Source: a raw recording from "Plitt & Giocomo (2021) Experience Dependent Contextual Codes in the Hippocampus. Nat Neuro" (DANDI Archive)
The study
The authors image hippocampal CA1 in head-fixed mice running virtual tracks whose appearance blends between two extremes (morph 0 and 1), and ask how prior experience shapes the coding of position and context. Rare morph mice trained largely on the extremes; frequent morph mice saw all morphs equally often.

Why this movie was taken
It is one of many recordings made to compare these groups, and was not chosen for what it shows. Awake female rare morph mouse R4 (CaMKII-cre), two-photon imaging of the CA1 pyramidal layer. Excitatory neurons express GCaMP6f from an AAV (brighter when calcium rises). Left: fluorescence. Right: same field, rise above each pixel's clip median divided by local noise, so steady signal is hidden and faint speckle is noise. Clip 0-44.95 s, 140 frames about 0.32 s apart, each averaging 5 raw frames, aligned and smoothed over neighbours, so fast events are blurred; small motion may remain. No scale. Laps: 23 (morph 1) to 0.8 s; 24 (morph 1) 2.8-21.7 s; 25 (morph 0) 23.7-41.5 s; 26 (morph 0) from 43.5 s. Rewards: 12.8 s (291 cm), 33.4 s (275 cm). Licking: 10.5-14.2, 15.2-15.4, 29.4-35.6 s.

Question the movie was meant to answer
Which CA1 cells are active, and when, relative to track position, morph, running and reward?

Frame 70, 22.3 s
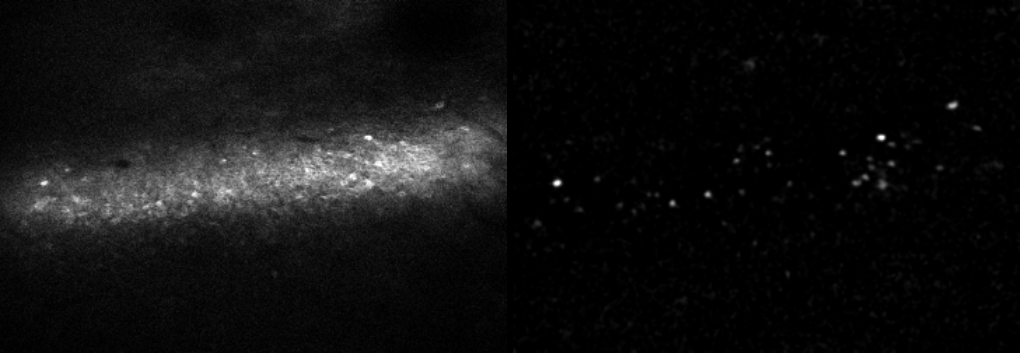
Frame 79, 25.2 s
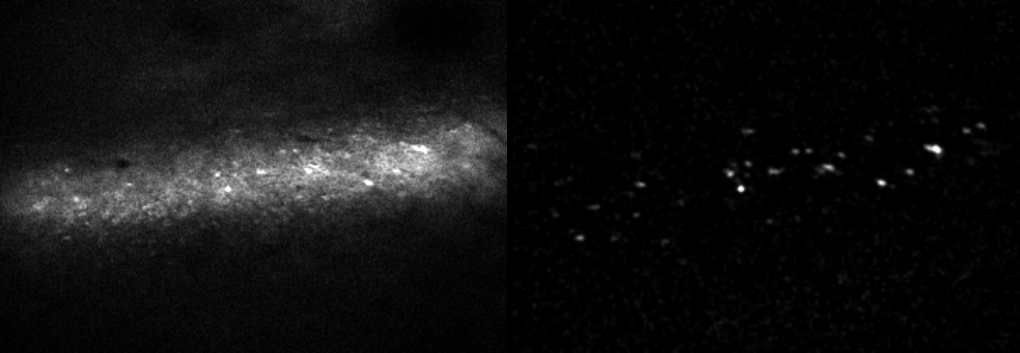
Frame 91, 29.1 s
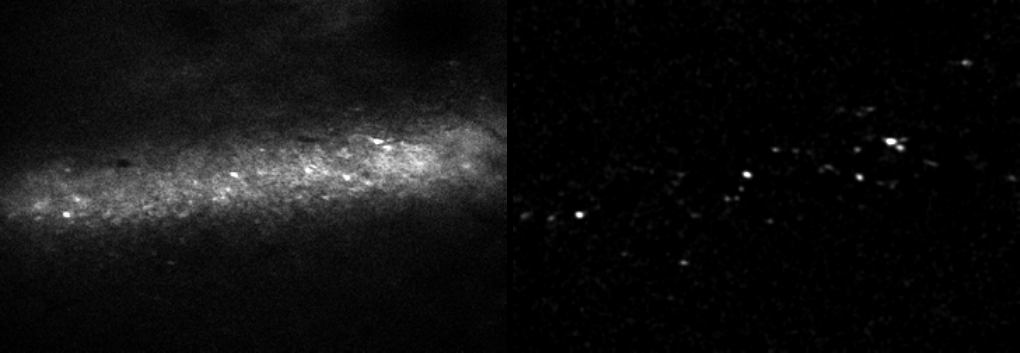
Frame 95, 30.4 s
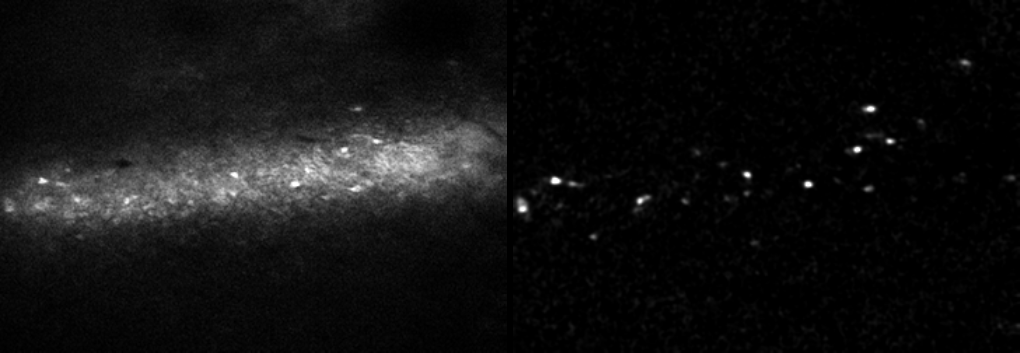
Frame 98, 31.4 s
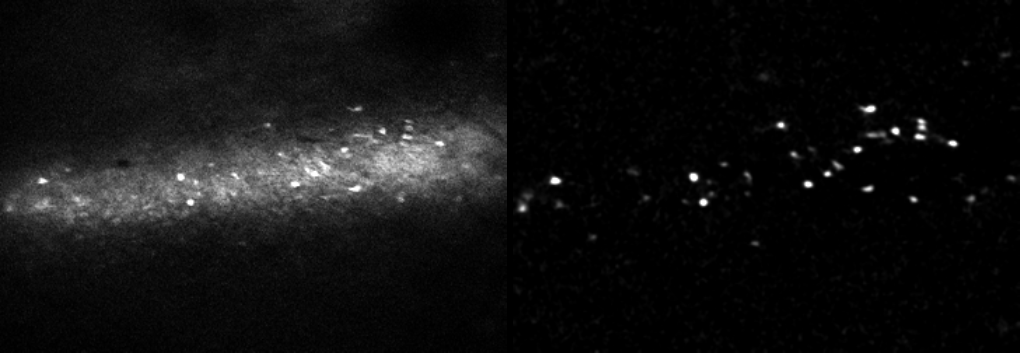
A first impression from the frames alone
A cell silent in the first gap bursts with dendritic signal before lap 25, then fires earlier at the next lap end: possible one-shot field formation. This cell is dark at 1.0-2.3 s. It then rises steeply in the next gap, faint 0.6 s after lap 24 ends and peaking near 23.3 s with radiating processes lit. On the following approach it is already rising by 40.1-40.4 s, more than a second before lap 25 ends, so it starts about 2 s earlier relative to lap end, and it is still weakly visible at 45.0 s. In other work, a single dendritic plateau can create a CA1 field that extends backward along the path on the next traversal (behavioural timescale plasticity). This pattern has the silence, the strong event with dendrites and the earlier return. It is a guess: the cell could instead already prefer the end or start of morph 0, since both active gaps precede morph 0 laps.

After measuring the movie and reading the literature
Not shown: a place field born in one event
One hippocampal neuron fires hard between two laps and starts about two seconds earlier at the next lap end, but it was already weakly active in the one earlier gap we can see and the track changed between the laps, so this clip cannot show that its place field was created in a single event.

What cannot be tested comes first. One-shot field formation needs silence over earlier laps, a larger formation event, and a stable field later. The clip holds one earlier gap and one later lap end, and the soma is saturated in the display, so none of these can be properly tested.

What is seen, in one cell: it rises just after lap 24 ends, peaks at 23.3 s and fades into lap 25. It rises again near 40 s, before lap 25 ends, an onset about 2.3 s earlier relative to lap end. Its thin processes light up, equally in both events (14.4 and 15.3), and 2 of 83 bright cells have larger halos.

The stated silence fails in 1 of 1 earlier gaps. A weak transient peaks at 2.6-2.9 s, within a pixel of the later event. Its footprint correlation, 0.90, is reached by 0.7% of 137 other blobs. It survives regression of neighbours at 6 SD, though 4% of random points in the layer do too, so I put contamination at about 10%.

Two measurements went against my first reading. Early shifts this large are not common: with symmetric windows, 2 of 18 lap-end cells in five movies move by 1.5 s or more, 1 of 17 without this cell. The earlier 6 of 42 came from biased windows. And the other recording of this mouse is weaker evidence than I said. Its field registers well to this one (masked r 0.59-0.69), but two sources lie within 4 pixels. The strongly gap-active one is not the nearer one; the nearer one is active in the gaps and also inside lap 14.

Could processing have made this? Averaging five raw frames and smoothing blur onsets by a few tenths of a second, not 2.3 s. The fixed contrast and gamma of the right panel dim weak signals (23 of 255 for the first-gap transient), which helps explain the apparent silence. Excerpting makes the event look like a first one. Rigid motion was 0.1 pixel or less in the frames tested.

The cause is untested. Lap 24 is morph 1 and lap 25 morph 0, so a response to the end of morph 0 would look alike. I favour existing weak activity that changed with lap or morph (65%), then strengthening and backward shift of an existing response (20%), then formation from silence (6%). These apply to this one cell only. The nearest paper opened, PMC12483510, describes spontaneous field formation in familiar corridors by the same criteria over many laps; only the timing in a gap would be new, and one cell cannot establish it. The source paper could not be opened.

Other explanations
(1) One-shot formation from silence (BTSP), about 6%. For: strong event, then onset 2.3 s earlier, in the seconds-long range of BTSP; an uncommon shift (1 of 17 other cells). Against: prior activity in 1 of 1 gaps; equal perisomatic signal in both events. Its three needed tests (absence over earlier laps, formation gain, stable later laps) cannot be run.
(2) Strengthening and backward shift of an existing weak field, about 20%. For: order weak, strong, strong and earlier; the rare shift. Against: morph changes between the laps; one later lap end only; gain is saturated.
(3) Pure morph 0 response, a form of the leading account. For: both strong gaps precede morph 0 laps. Against: weak response before lap 24 (morph 1). The other movie cannot decide it, because two sources are mixed there.
(4) Contamination: under 2% for the strong events, about 10% for the weak one. A neighbour at (370,170) is active at the same time, and the regression was fitted on quiet periods, so bleed-through may be under-corrected; shape and centroid favour this cell. Rigid motion is 0.1 px or less in the 20 frames tested.

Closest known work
Nearest: PMC12483510 (eLife 2025; opened, passages). Same: spontaneous field formation in familiar virtual corridors judged by formation-lap gain plus backward shift (311 BTSP-like, 58 non-BTSP-like). It also reports large solitary transients that form no field. Differs: many laps per field. Left as new here: only that the event falls in the gap between laps, which one cell cannot establish.
PMC8776257 (eLife 2021; opened, passages): induced plateaus form or move fields, with a longer time window before the plateau than after. Differs: intracellular recording, induced plateaus.
PMC8137926 (Nat Commun 2021; opened, passages): CA1 fields shift from lap to lap, mostly backward, with large shifts weakly biased to the track end. Differs: novel track, many laps.
PMC13247236 (abstract only): BTSP-like non-spatial responses. PMC12229891 (abstract only): space- and goal-referenced CA1 cells.

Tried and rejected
Formation gain from peak dF (0.67 v 0.65): saturated. Population shifts with wide windows: 7 cells, then 6 of 42; replaced by symmetric windows, 2 of 18, which went against my claim that such shifts are ordinary. Gap tuning in rec_15970527: the ROI with 81% of its signal in gaps (circular-shift fraction 0.007) is centred at (336,160), not the registered (337,157), and 9.6% of that movie's ROIs have an equal or higher gap fraction. A 6-part NMF splits it: a strongly gap-active source at (336.1,161.5) and a weaker one at (337.4,157.8), nearest our cell, with peaks 65 at 0-3.8 s, 49 in gap 13, 36 in gap 14, but also 52 at 32-35 s inside lap 14 after reward; a 4-part fit does not separate them. Hence withdrawn as evidence of gap selectivity. The end of lap 23 is unseen: the clip starts at 449 cm. rec_15970462 was not opened.

